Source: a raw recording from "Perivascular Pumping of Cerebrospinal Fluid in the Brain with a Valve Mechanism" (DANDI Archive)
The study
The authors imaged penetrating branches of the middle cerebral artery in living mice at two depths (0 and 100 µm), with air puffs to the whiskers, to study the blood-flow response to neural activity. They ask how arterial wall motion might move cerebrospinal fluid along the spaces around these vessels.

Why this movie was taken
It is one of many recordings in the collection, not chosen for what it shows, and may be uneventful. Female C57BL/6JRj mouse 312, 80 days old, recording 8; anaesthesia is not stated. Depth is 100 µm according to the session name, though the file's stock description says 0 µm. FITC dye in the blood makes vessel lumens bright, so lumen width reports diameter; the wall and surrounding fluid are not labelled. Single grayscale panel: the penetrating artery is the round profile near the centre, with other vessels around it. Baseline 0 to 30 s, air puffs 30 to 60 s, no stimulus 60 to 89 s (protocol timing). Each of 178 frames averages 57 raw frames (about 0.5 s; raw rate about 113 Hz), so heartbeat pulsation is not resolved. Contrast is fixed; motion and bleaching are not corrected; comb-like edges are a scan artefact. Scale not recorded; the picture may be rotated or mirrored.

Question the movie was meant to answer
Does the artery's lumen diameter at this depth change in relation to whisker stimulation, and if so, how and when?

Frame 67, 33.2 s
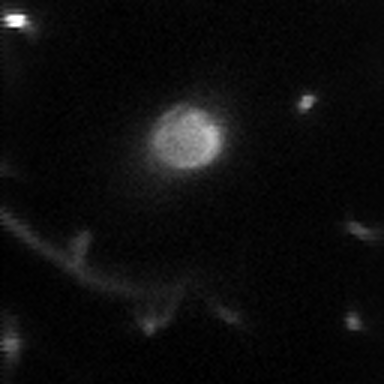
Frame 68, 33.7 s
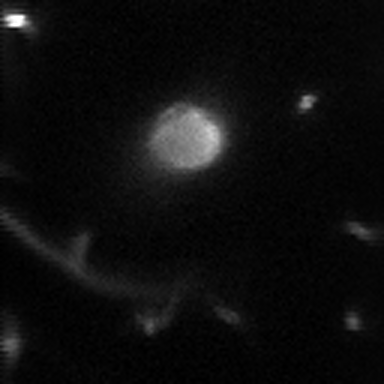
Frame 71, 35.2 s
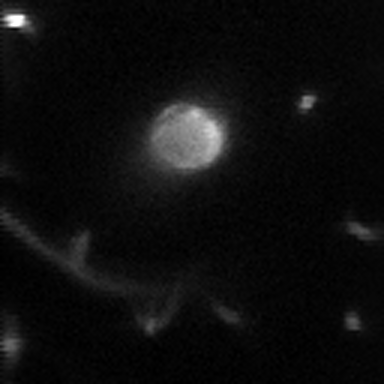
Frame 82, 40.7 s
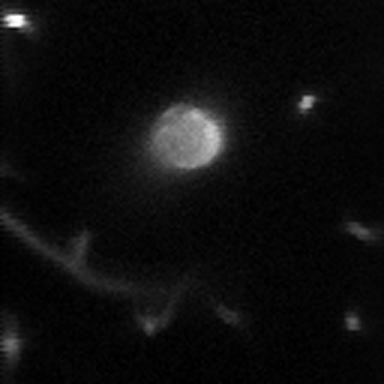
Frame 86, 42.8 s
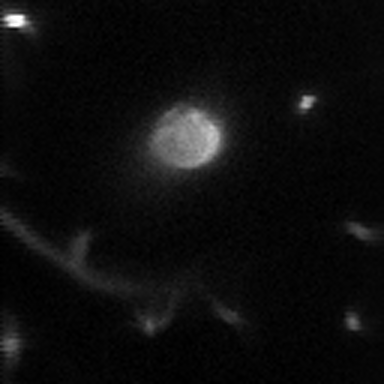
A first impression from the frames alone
The arteriole dilates twice within one puff period, fully resets between, and the second dilation is larger. Seen: the lumen widens abruptly from about 32.7 s, plateaus to about 39 s and returns to within about a percent of baseline by 48 s while the puffs continue. It widens abruptly again from about 51.5 s, peaks a few percent beyond the first plateau near 53.8 s, and is already narrowing before 60 s. No third dilation appears by 89 s, although the spacing of about 19 s would predict one near 71 s. Known: sustained stimulation usually gives an early peak followed by a plateau or slow decline. Inference: a full reset followed by a larger event does not suit simple adaptation or one decaying vasodilator signal. Stimulation may trigger discrete relaxation events with a refractory recovery, gate a slow vasomotor oscillation only while it lasts, or provoke intermittent whisking or arousal. My earlier notes record a second dilation in the other recording of this artery, but earlier and smaller, so the timing is not fixed.

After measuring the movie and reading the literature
Brain artery widens twice during one whisker stimulus
During half a minute of air puffs to a mouse's whiskers, a small artery diving into the brain widened by about a sixth, narrowed back, and widened again about as strongly; similar repeat widenings appeared in four of six recordings, but their timing varied and their cause was not tested.

A penetrating artery 100 µm below the cortical surface dilated twice during one 30 s train of whisker puffs. Its lumen widened between 32.2 and 34.2 s to a mean of +16.0% at 34-39 s, returned to -0.1% at 46-51 s, widened again from about 51.3 s to +20.0% at 53.8 s, and was narrowing before 60 s. Two measures agree, and frame noise is about 1.1%. The outline stays crisp and reference-vessel sharpness is unchanged. Averaging over 0.5 s cannot create events 19 s apart. The observation stands, with one correction: because tone was about 2% low just before the puffs, the two rises are equal within noise (18.7 and 20.1%), and only the second peak is higher.

Counted across movies, the claim narrows. Two or more upstrokes starting within the puffs occur in 4 of 6 movies, from 2 of 4 mice. A near-complete reset occurs in 2 of 6, both from mouse 312. A clearly larger second rise within the puffs occurs in 0 of 6; the same artery in recording 601 rose 19.6% and then 8.1%. Mouse 620 had its largest upstroke at 59.9 s, as the puffs ended, and mouse 562 did not respond.

What causes the second dilation is untested: there is no behavioural record, stimulus log, neural signal or puff-free trial. The first upstroke begins at about 32 s in the four movies with a sharp one, whereas later ones are scattered, and a few isolated upstrokes occur outside the puffs. That favours one evoked response plus a separate event from behaviour, arousal or slow vasomotion. Several measurements go against this. No tissue jump precedes the second dilation. No unstimulated upstroke approaches its size. Late events lean towards the puff period: 6 of 11, circular-shift p = 0.034, though rate tests give p = 0.05-0.33. One study also saw no dilation with spontaneous whisking. I therefore give this class only about even odds.

The nearest opened paper reports a two-phase response to 30 s puffs in awake mice, with smooth-muscle calcium falling at about 2.5 s and again at 20-30 s. The second rise here, 21 s after puff onset, fits that timing; the reset and the scatter fit less well. A restarted puff train cannot be excluded.

The source paper was identified but could not be opened, so whether it plots this is unknown. What may be new is small: separate dilations with recovery between them, in 2 of 6 movies of one mouse. The phenomenon is real and belongs to a known kind.

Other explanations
(1) Two-phase neurovascular coupling with an astrocyte/NMDA-receptor-dependent late phase, about 27%. For: PMC9780254 reports bimodal dilation to 30 s puffs and two smooth-muscle calcium drops at about 2.5 s and 20-30 s; second rise here is 21 s after puff onset. Against: that late phase escalates on a maintained dilation, while here it resets; late events in other movies start 8-20 s after puff onset.
(2) Stimulation gating or seeding discrete or slow oscillatory dilations, about 15%. For: 6 of 11 events other than the first evoked ones fall in 35-59 s; circular-shift p = 0.034, for one threshold and without correction. Against: rate tests at five thresholds and two measures give p = 0.05-0.33; no fixed period; six movies and four mice, not independent. Borderline, not shown. The first reader's refractory recovery was not testable.
(3) Interrupted or hand-restarted puffs, about 6%. No stimulus log. Against: second onsets differ by 3.5 s between two recordings of one artery.
(4) Focus change or motion, about 2%. Tissue displacement follows diameter with zero to one frame of lead (r = -0.85 and -0.86), so it cannot be ordered in time; a lead of up to 0.5 s is not excluded. Size, crisp edges and stable sharpness argue against it.
(5) Averaging of 57 raw frames (0.5 s) hides heartbeat and slightly slows the upstrokes, but cannot make two events 19 s apart. The fixed contrast and enlargement do not vary in time. The excerpt leaves out only the last 54 of 10,200 raw frames.

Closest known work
Nearest: PMC9780254 (opened, passages read): awake mice, penetrating arterioles, 30 s whisker puffs, bimodal dilation and two smooth-muscle calcium drops. Same: stimulus length, vessel type, two phases. Differs: late phase escalates without a reset, from averaged data. Left as new: single-movie dilations with a near-complete reset between them, in 2 of 6 movies of one mouse.
PMC8802326 (opened): fidgeting and arousal drive large dilations; differs, not a test of repeated events in a 30 s puff train.
PMC13138759 (opened): model in which delayed myogenic feedback gives about 0.1 Hz vasomotion, disrupted in the active state; differs, model only and faster than the 19 s interval here.
PMC12886521 (opened): FITC-filled penetrating arterioles, 5 s puffs, no dilation with spontaneous whisking; differs, short stimulus.
PMC11023696 and PMC7758068 (not opened, abstracts): vasomotion entrained by 0.25 Hz visual stimulation; sleep dilations larger than evoked ones.

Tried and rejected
An initial half-maximum with a misplaced brightness reference gave only about 4-7% and was replaced by a check. Fixed 19 s rhythm: rejected, intervals differ and no third event. Larger second dilation as a rule: 0 of 6 within the puffs (601 rises 19.6 then 8.1%; 596 5.2 then 5.8%, within noise; 613 11.0, 4.2, 6.8%). Puff gating: rate tests p = 0.05-0.33, circular shift p = 0.034; a first all-event test, p = 0.002, is not used because it counts the first evoked dilations. Movement before the second dilation: none found at 0.5 s resolution. A first displacement run failed on a software argument and was repeated.

